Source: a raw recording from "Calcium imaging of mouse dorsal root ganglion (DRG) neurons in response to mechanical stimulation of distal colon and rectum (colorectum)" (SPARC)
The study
The authors keep mouse colorectum, spinal nerves and dorsal root ganglia (DRG) connected ex vivo in 32–34°C Krebs solution, stimulate the colorectum mechanically and chemically, and map which DRG neurons respond and where they lie.

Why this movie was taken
It is one of many recordings collected across ganglia, mice and stimuli, not chosen for its content. It shows the L2 DRG of mouse 20201008 (saline group; sex not given) during graded colorectal distension (steps from 15 to 60 mmHg, read from the file name). VGLUT2 neurons express the calcium sensor GCaMP6f (VGLUT2-Cre x Ai95D; brighter when calcium rises). Only a small share of a ganglion's neurons serve the colon. "Lyr3" probably means a third focal layer (unconfirmed). Left: widefield fluorescence, reduced in size. Right: same field, aligned, each spot's rise over baseline relative to its surroundings (black none, white 7%), lightly smoothed. The right panel hides field-wide changes; movement, focus shifts or debris can light it up, and rings or crescents during shifts are probably dust. 175 frames, one in 7 of 1225, so brief events can be missed. No time stamps, stimulus times or scale; complete recordings in this series last about 30 to 35 s.

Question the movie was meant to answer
Do any neurons in this ganglion change calcium during colorectal distension, and if so which, where and when?

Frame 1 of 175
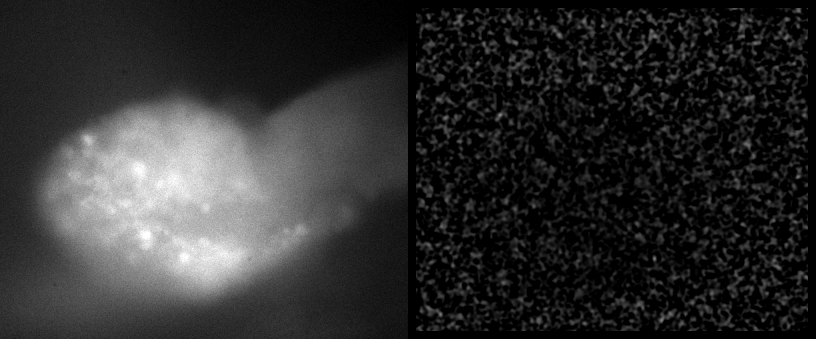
The L2 ganglion houses the cell bodies of sensory neurons, each with one axon that splits into a branch to the periphery and a branch to the spinal cord. Other mouse work puts the thoracolumbar cell bodies serving the colon mainly at T10-L1 (PMC6288476, PMC11263295), reached through the splanchnic nerves, so L2 probably holds few. When the gut wall stretches, mechanically gated channels in sensitive endings depolarize the membrane and spikes travel toward the cord. Spikes that also invade the soma open voltage-gated calcium channels, and GCaMP6f reports that calcium entry. Graded distension therefore asks which somata are wired to the colon and at what pressure they are recruited; most neurons here serve other targets and should stay silent.

The ganglion now appears to be at rest. Its oval body joins a paler trunk of nerve or root, where axons run with few somata. VGLUT2-lineage neurons stand out as bright spots, densest at the end away from the trunk and along one margin, with a few strung along the trunk's edge. This brightness probably reflects sensor expression, resting calcium and focal depth rather than firing, because the change map shows only fine noise and no soma-sized rise. Deeper neurons blur into the general glow, so weak responses there could be missed.

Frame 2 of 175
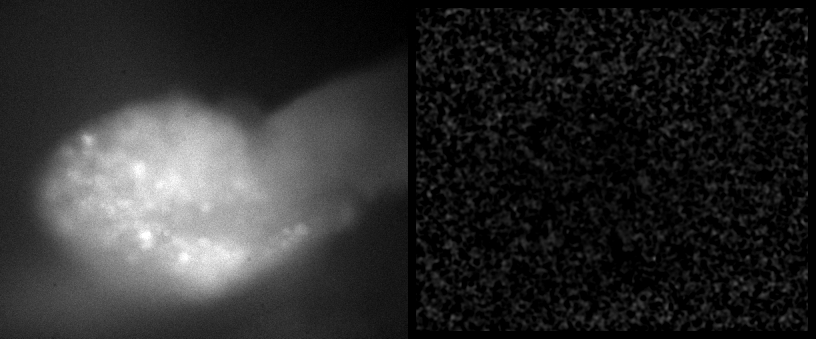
The ganglion's neurons stayed at rest over this interval: no VGLUT2-lineage soma gained GCaMP6f signal, and the same cells stand out at the same brightness at the far end, along the margin and beside the trunk. The change map holds only fine grain, which is strongest outside the ganglion where little sensor light is collected, and it is weaker than before even there, so that fading is camera noise and not a fall in neuronal calcium.

With roughly a fifth of a second between these frames, if this recording has the usual length, a soma firing a burst should still be glowing, because GCaMP6f signals in cell bodies typically take several tenths of a second or longer to decay. A single spike could still be too small to see. The quiet fits either a colon not yet distended or pressure below the threshold of any colonic afferent in focus; without stimulus times, these cannot be separated.

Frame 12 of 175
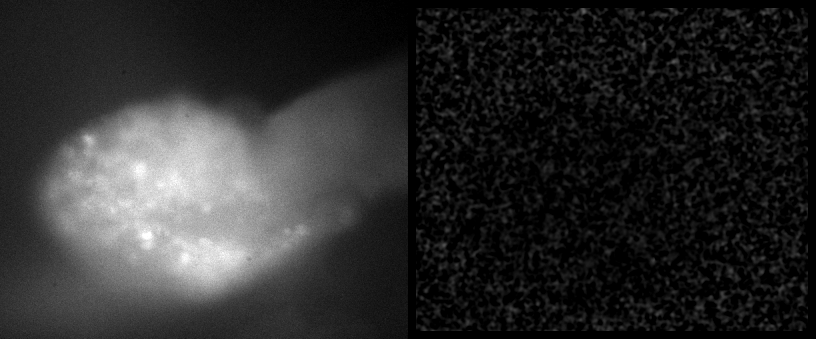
The first pull on the ganglion has begun, while its neurons stay quiet. About a second and a half in, assuming the usual recording length, the whole tissue starts to slide toward its trunk and over roughly the next second moves by less than a tenth of a soma's width. A colon being filled would tug its nerves in this way, so this may be the start of a pressure step, but one small shift could also be drift.

No VGLUT2-lineage soma built up calcium at the far end, along the margin or beside the trunk. As the slide began, a small spot on the dim trunk tissue beside the marginal somata brightened by about 4% in a single sampled frame and was back to baseline in the next, with a faint bright-dark pair shortly after. It is narrower than the neighbouring somata, has no visible cell under it and faded faster than GCaMP6f usually does, so a small structure jolted by the movement is more likely than a firing neuron.

Before the slide, none of the neurons in focus showed spontaneous bursting, which fits uninjured DRG somata that rarely fire without input from their endings. Slowly adapting afferents would be expected to accumulate calcium if pressure is now held. Splanchnic stretch afferents adapt faster than pelvic ones (PMC6288476), so a short burst could slip between samples.

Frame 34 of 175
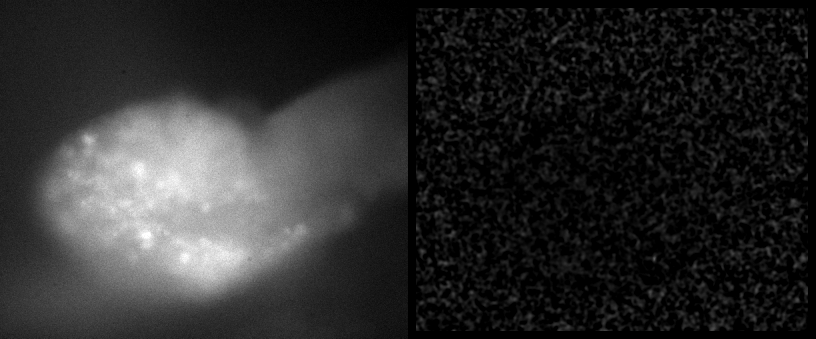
The ganglion was held toward its trunk and then let go, and its L2 neurons stayed silent through both. It crept a little farther toward the trunk for about three to four seconds, then slid back within about 0.2 to 0.4 s, a couple of frames before the latest one. The whole pull lasted roughly four to five seconds, which is close to the 5-s pressure steps used in a related colorectal preparation (PMC6513768). A fast end after a steady hold suits a pressure step, probably the lowest, better than drift does, although no pressure trace confirms it.

No VGLUT2-lineage soma held a calcium rise during the pull or at its end, at the far end, along the margin or beside the trunk. Silence in a lumbar ganglion fits known wiring. In mice, mesenteric and serosal endings make up most mechanosensitive splanchnic afferents and have high distension thresholds, while low-threshold muscular ones are only about 10% and are commoner in the pelvic pathway to lumbosacral ganglia (PMC6288476). Few cells here may therefore be recruitable by gentle stretch, and the low-threshold ones are the only cells expected to answer a first, small step.

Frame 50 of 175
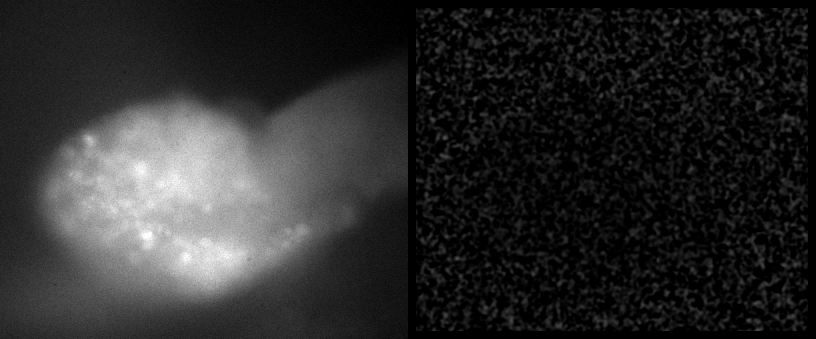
A second, somewhat larger pull has drawn the ganglion toward its trunk, and the L2 neurons still show no detectable response. After about a second and a half near its resting position the tissue slid along the nerve axis within about half a second, and it has stayed displaced for almost two seconds, about ten in total if the recording has its usual length. Two like-shaped pulls, the later one larger, make rising pressure steps more likely than random drift, and this one may be the second pressure.

No VGLUT2-lineage soma holds a calcium rise at the far end, along the margin or beside the trunk. The small spot beside the marginal somata flickered again, more weakly, as the slide began, and the same bright-dark pair followed about 0.4 s later. Calcium does not leave a paired dimming next to its rise, so this repeat favours a structure shifted by each pull.

Sensory neurons in a DRG have few if any synapses on one another, so each soma should report mainly its own axon's traffic. Other work shows that spikes usually invade the soma but can fail at the axon's T-junction, particularly in C fibres at high firing rates. A soma could therefore under-report its ending, though sustained drive should still leave some calcium signal.

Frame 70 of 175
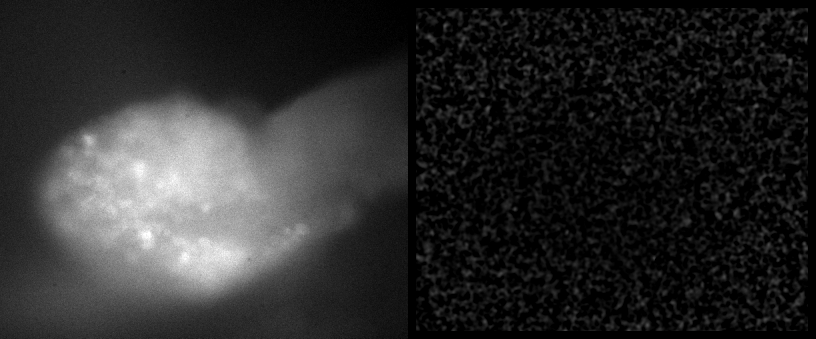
The second pull has ended without recruiting a neuron. The ganglion stayed displaced toward its trunk until about a second before the latest frame, then slid back within about 0.2 s, so this pull lasted about as long as the first. The matching duration points to a timed stimulus acting through the nerve, probably a pressure step that was switched on and off, and it makes a spontaneous colonic contraction less likely.

No VGLUT2-lineage soma built up calcium at the far end, along the margin or beside the trunk, during the hold or after it, about 12 to 14 seconds in total if the recording has its usual length. A faint speck over the dense group lies on a fixed dust mark that the tissue slides beneath, so it is no soma response.

If two steps have now passed, low-threshold stretch afferents have had their chance, and the silence argues against strongly driven ones in this focal layer. High-threshold afferents could still join near 60 mmHg. Other work also describes "silent" colonic afferents that ignore distension until inflammatory mediators sensitize them (PMC6288476). In a saline-group mouse, such neurons would probably stay quiet even though they innervate the gut.

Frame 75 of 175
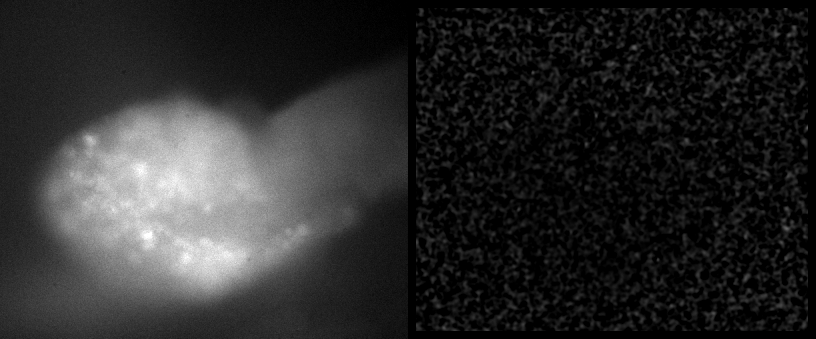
A third pull has started, larger than the first two, and the L2 neurons remain silent at its onset. After a pause of about a second and a half the somata moved together toward the trunk within about 0.4 s. The equal spacing and growing size of the pulls fit a rising series of colorectal pressures transmitted along the nerve, so this is probably the third step; pressure itself is not recorded.

No VGLUT2-lineage soma in the dense far end, along the margin or beside the trunk gained calcium. The small spot beside the marginal somata flickered once more as the slide began and was gone in the next sampled frame, too fast for the usual decay of GCaMP6f in a soma.

The movement is a small test in itself. In other work, DRG somata as well as endings carry mechanically gated channels such as Piezo2, so strong deformation could in principle excite them directly. The tissue slid by only about a tenth of a soma's width, and the strain on each cell was evidently too small to produce a detectable response.

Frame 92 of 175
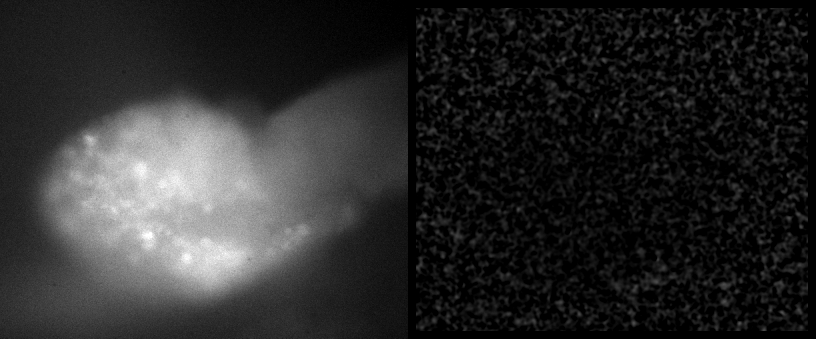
The ganglion is being held toward its trunk through the third pull, and no L2 neuron shows a clear response after more than three seconds of it, about 16 to 18 in total if the recording has its usual length. No VGLUT2-lineage soma in the dense far end or beside the trunk holds a calcium rise. If this step is near 45 mmHg, it exceeds the noxious level for mouse colon, so any well-connected high-threshold afferent in focus should be near or above its threshold.

A faint, patchy lift lies over the crowded somata along the margin nearest the trunk. It has been present at a low level for a second or two, is clearest in the latest frame, amounts to about half a percent and is wider than one cell. Weak calcium entry in blurred, deeper somata could produce it. Tissue tilted or shifted by the pull could do so too, since a small change across such a bright, crowded group mimics a rise. A calcium signal should settle onto particular cells and decay over several tenths of a second after release, whereas a movement effect should follow the tissue.

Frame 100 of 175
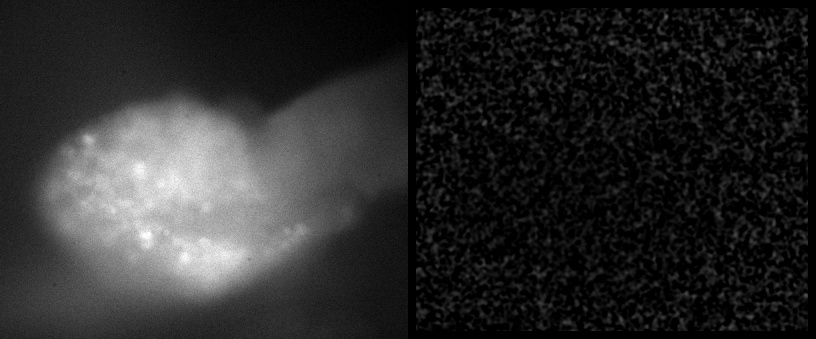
The third pull has ended, and the faint lift over the crowded margin faded with it. The ganglion stayed displaced until about half a second before the latest frame, then slid back away from its trunk within about 0.4 s. The pull lasted four to five seconds, the same as the two before it, so the release is probably the end of a pressure step.

The margin's lift weakened over about a second, reached its resting level around the release and never settled onto a particular cell. That course leans toward movement or tilt of the tissue rather than firing, although a weak response shared by deep, blurred cells would also be expected to subside as pressure falls.

Roughly 17 to 20 seconds in, if the recording has its usual length, no VGLUT2-lineage soma in focus shows a calcium rise during or after the three pulls. Afferents driven throughout a held pressure should have kept refilling their somata with calcium, so strongly driven, slowly adapting colonic neurons are probably absent from this focal layer.

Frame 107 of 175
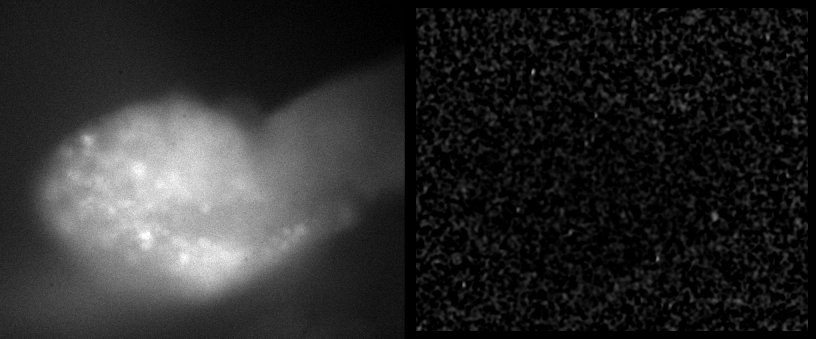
A fourth pull, the largest so far, is drawing the L2 ganglion toward its trunk, and its neurons show no convincing response. After more than a second at rest the whole tissue slid along the nerve axis in the last 0.2 to 0.4 s, by about a fifth of a soma's width. It came at the same interval as the earlier onsets, so this is probably the highest pressure step. Several pinpoints lit together in the change map at fixed dust marks; the stored frames were shifted back to follow the tissue, so the dust jumps instead, and these report displacement and not calcium.

One rounder spot beside the marginal somata appeared with the slide, about 4% above baseline and the strongest flicker there yet. The same place flickered at the start of each earlier pull, which no other part of the tissue did so consistently, so it is tied to the onset of the pull. A rapidly adapting afferent could fire in that way. However, the spot is narrower than the neighbouring somata, lies on dim trunk tissue without a visible cell and would have had to respond even to the weakest step, while many splanchnic afferents have high thresholds. A small structure jolted by each pull remains more likely.

A faint lift along the crowded margin is returning too, again wider than any one cell.

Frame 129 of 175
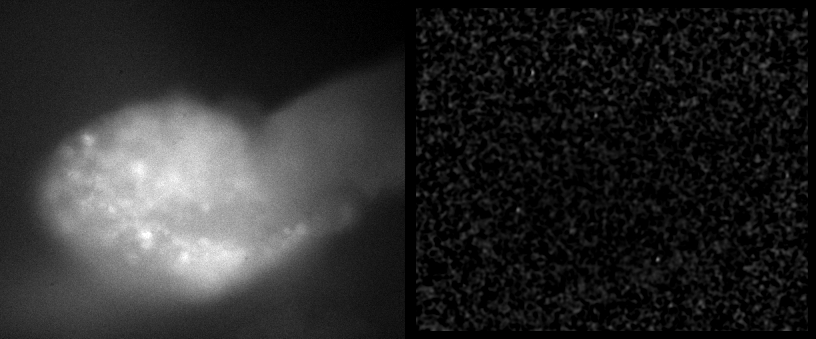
The ganglion is held toward its trunk through the fourth pull, now about four to five seconds long, and no L2 neuron shows the sustained calcium expected of a strongly driven, slowly adapting afferent. If this is the step near 60 mmHg, it should exceed the threshold of most serosal and mesenteric afferents, which other work places at high distension pressures (PMC6288476). VGLUT2-lineage somata at the far end, along the margin and beside the trunk changed by no more than about 1%, apart from one under a dust mark, while the pinpoints at the dust marks persist because the tissue stays displaced.

The rounder spot beside the marginal somata faded within about 0.2 to 0.4 s and was followed by a bright-dark pair at the same place, the sequence it showed in earlier pulls. A paired dimming is what a small structure leaves when it shifts and is not expected from calcium. A dim, rapidly adapting neuron is therefore unlikely, though motion and a small calcium signal could coexist there.

The diffuse lift along the crowded margin has lasted through the hold, at about 1%, larger than in the third pull. It still picks out no single cell. Its growth with displacement suggests tissue tilt or shift, but weak activity in deep neurons is not excluded.

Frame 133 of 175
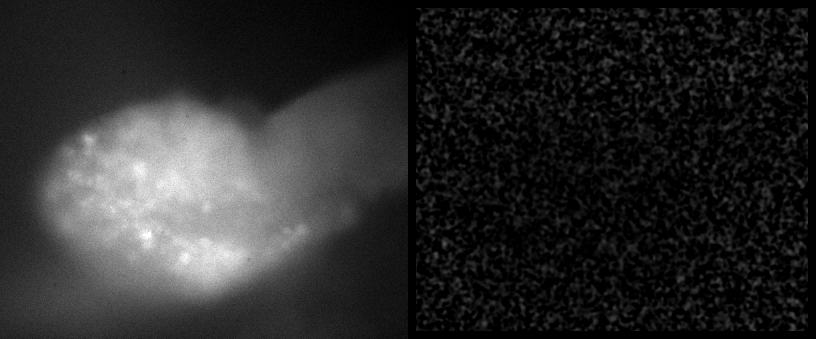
The fourth pull has ended, and the L2 ganglion has slid back away from its trunk while its neurons stay silent. The return took roughly 0.2 to 0.4 s, assuming the usual recording length, and the pinpoints at the dust marks faded with it, confirming that they reported displacement rather than calcium. No VGLUT2-lineage soma at the far end, along the margin or beside the trunk gained signal, and the diffuse margin lift vanished together with the displacement, faster than calcium usually clears from somata.

The ganglion has now been pulled four times, each for about four to five seconds with about one and a half seconds between, and each pull was larger than the last. Recordings at two other focal depths of this ganglion show the same four pulls at the same times. A related preparation used four computer-controlled steps of 15, 30, 45 and 60 mmHg lasting 5 s (PMC6513768), so the pulls very probably mark those steps, with the colon tugging on its nerves as it fills. That makes the movement a usable clock for the distension, although it does not report the pressure itself. Random stage drift or spontaneous contraction would hardly repeat on this schedule.

The release did not re-light the spot beside the marginal somata, so that spot follows the onset of each pull and not its end.

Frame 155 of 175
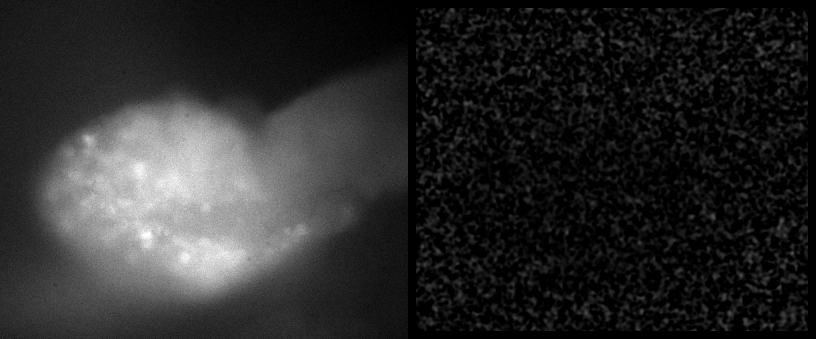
The L2 neurons stayed silent for roughly four more seconds, about 27 to 31 in total if the recording has its usual length. No VGLUT2-lineage soma at the far end, along the margin or beside the trunk built up calcium, the change map shows only reshuffling grain, and the spot beside the marginal somata shows no flicker like those at the start of each pull. The ganglion has stayed at its resting position since sliding back and no fifth pull has followed, so the pressure series is probably over and no neuron gave a delayed response to its end.

If the four pulls were the four pressures, even high-threshold colonic afferents have had their chance. The ganglion's movement also shows that something tugged on its nerve, so the silence is unlikely to mean that the colon was never distended. It still has no positive control for conduction. Steady GCaMP6f brightness, apart from slight bleaching, shows that the cells contain sensor, but not that their axons to the colon still conduct. Lack of colonic wiring, unmet thresholds, failed conduction and activity outside this focal layer therefore all remain possible.

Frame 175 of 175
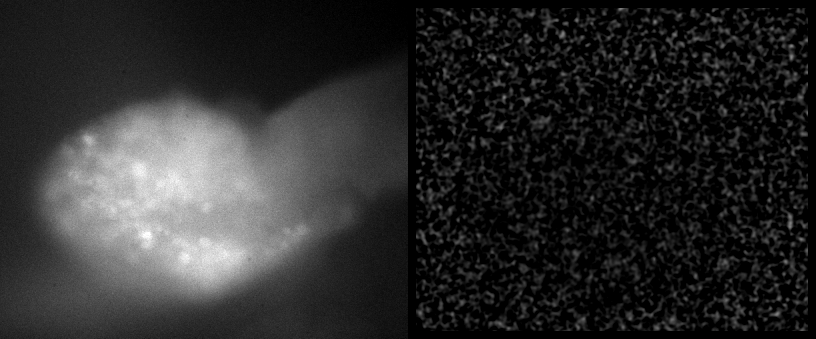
The L2 neurons end the recording as they began: over the last three to four seconds, assuming the usual length, no VGLUT2-lineage soma at the far end, along the margin or beside the trunk built up calcium, and the ganglion stayed at its resting position. The grain in the change map strengthens in the final frame, but across the whole field, including where there is no tissue, so it is noise, probably from less smoothing at the end of the recording, and not a late discharge.

For this focal layer, the answer is therefore no clear, sustained response to distension, even though four rising pulls on the ganglion very probably mark the four pressures. The brief spot beside the marginal somata came at the start of every pull, but its speed, its narrow shape and the paired dimming after it fit a displaced structure better than a neuron. The silence fits the few colonic somata expected at L2 and the high stretch thresholds of many splanchnic afferents. Other layers of this ganglion, or L6 and S1 ganglia supplied by the pelvic pathway, could still contain responders, and a positive control would be needed to call these neurons insensitive.

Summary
L2 sensory neurons have endings in peripheral tissues, probably only a few of them in the colorectum. Stretch opens mechanically gated channels in sensitive endings, spikes travel toward the cord, and those that invade the soma let in calcium, which GCaMP6f reports. In this ganglion, VGLUT2-lineage somata crowd the end away from the trunk and one margin, with a few strung along the trunk's edge. The ganglion was pulled toward its trunk four times, each pull larger than the last (frames 8-31, 41-64, 73-97 and 106-129), held for four to five seconds and released, assuming a 30-35 s recording. Two other focal layers of this ganglion moved on the same schedule, which matches four 5-s steps of 15, 30, 45 and 60 mmHg in a related preparation (PMC6513768). The pulls therefore very probably mark the distension. No soma showed a sustained rise during any of them or afterwards. A small spot beside the marginal somata flickered at the start of each pull, most clearly at frames 8 and 106-107, and a diffuse lift of about 1% or less lay over the crowded margin during the third and fourth.

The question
The movie answers this for one focal layer. No VGLUT2-lineage soma in focus showed a clear, sustained calcium rise in any of the four pulls, as frames 30, 60, 92 and 129 illustrate; apart from one soma under a dust mark, the brighter somata changed by no more than about 1%. The one candidate is the spot beside the marginal somata. It is tied to the start of every pull, but it lies on dim tissue without a visible soma, cleared within 0.2 to 0.4 s and was followed by a bright-dark pair, so I would count it as a shifted structure and not as a responder. The margin lift settled on no cell and vanished with the displacement, and the pinpoints at frames 107-129 are displaced dust. Pressure was not recorded and there is no positive control, so silence cannot be called insensitivity. Brief bursts, weak responses, deeper cells and other layers could be missed.

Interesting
1. The ganglion's movement works as a clock for the stimulus. Pulls that grow in size and repeat on one schedule across layers suggest that the filling colon tugs the ganglion through its nerve. I am confident of the movement and fairly confident of its cause. A synchronized pressure trace, then repeats with the nerve slackened, would test it.

2. The spot at each pull onset could be a rapidly adapting afferent, as some splanchnic afferents are, or a small structure jolted by the pull. My confidence in a neuron is low, because it flickered even in the weakest pull and showed paired dimming. Motion-corrected traces from all 1225 frames and repeats with nerve conduction block would decide; colonic retrograde label would show whether it serves the gut.

3. Somata showed no clear response to four displacements of the ganglion, the largest about a fifth of a soma's width, although DRG somata can carry mechanically gated channels in other work. The strain may be too small, or these somata poorly mechanosensitive. I am fairly sure of the silence, not the reason. Calibrated ganglion stretch, followed by high potassium to check the sensor, would separate these.

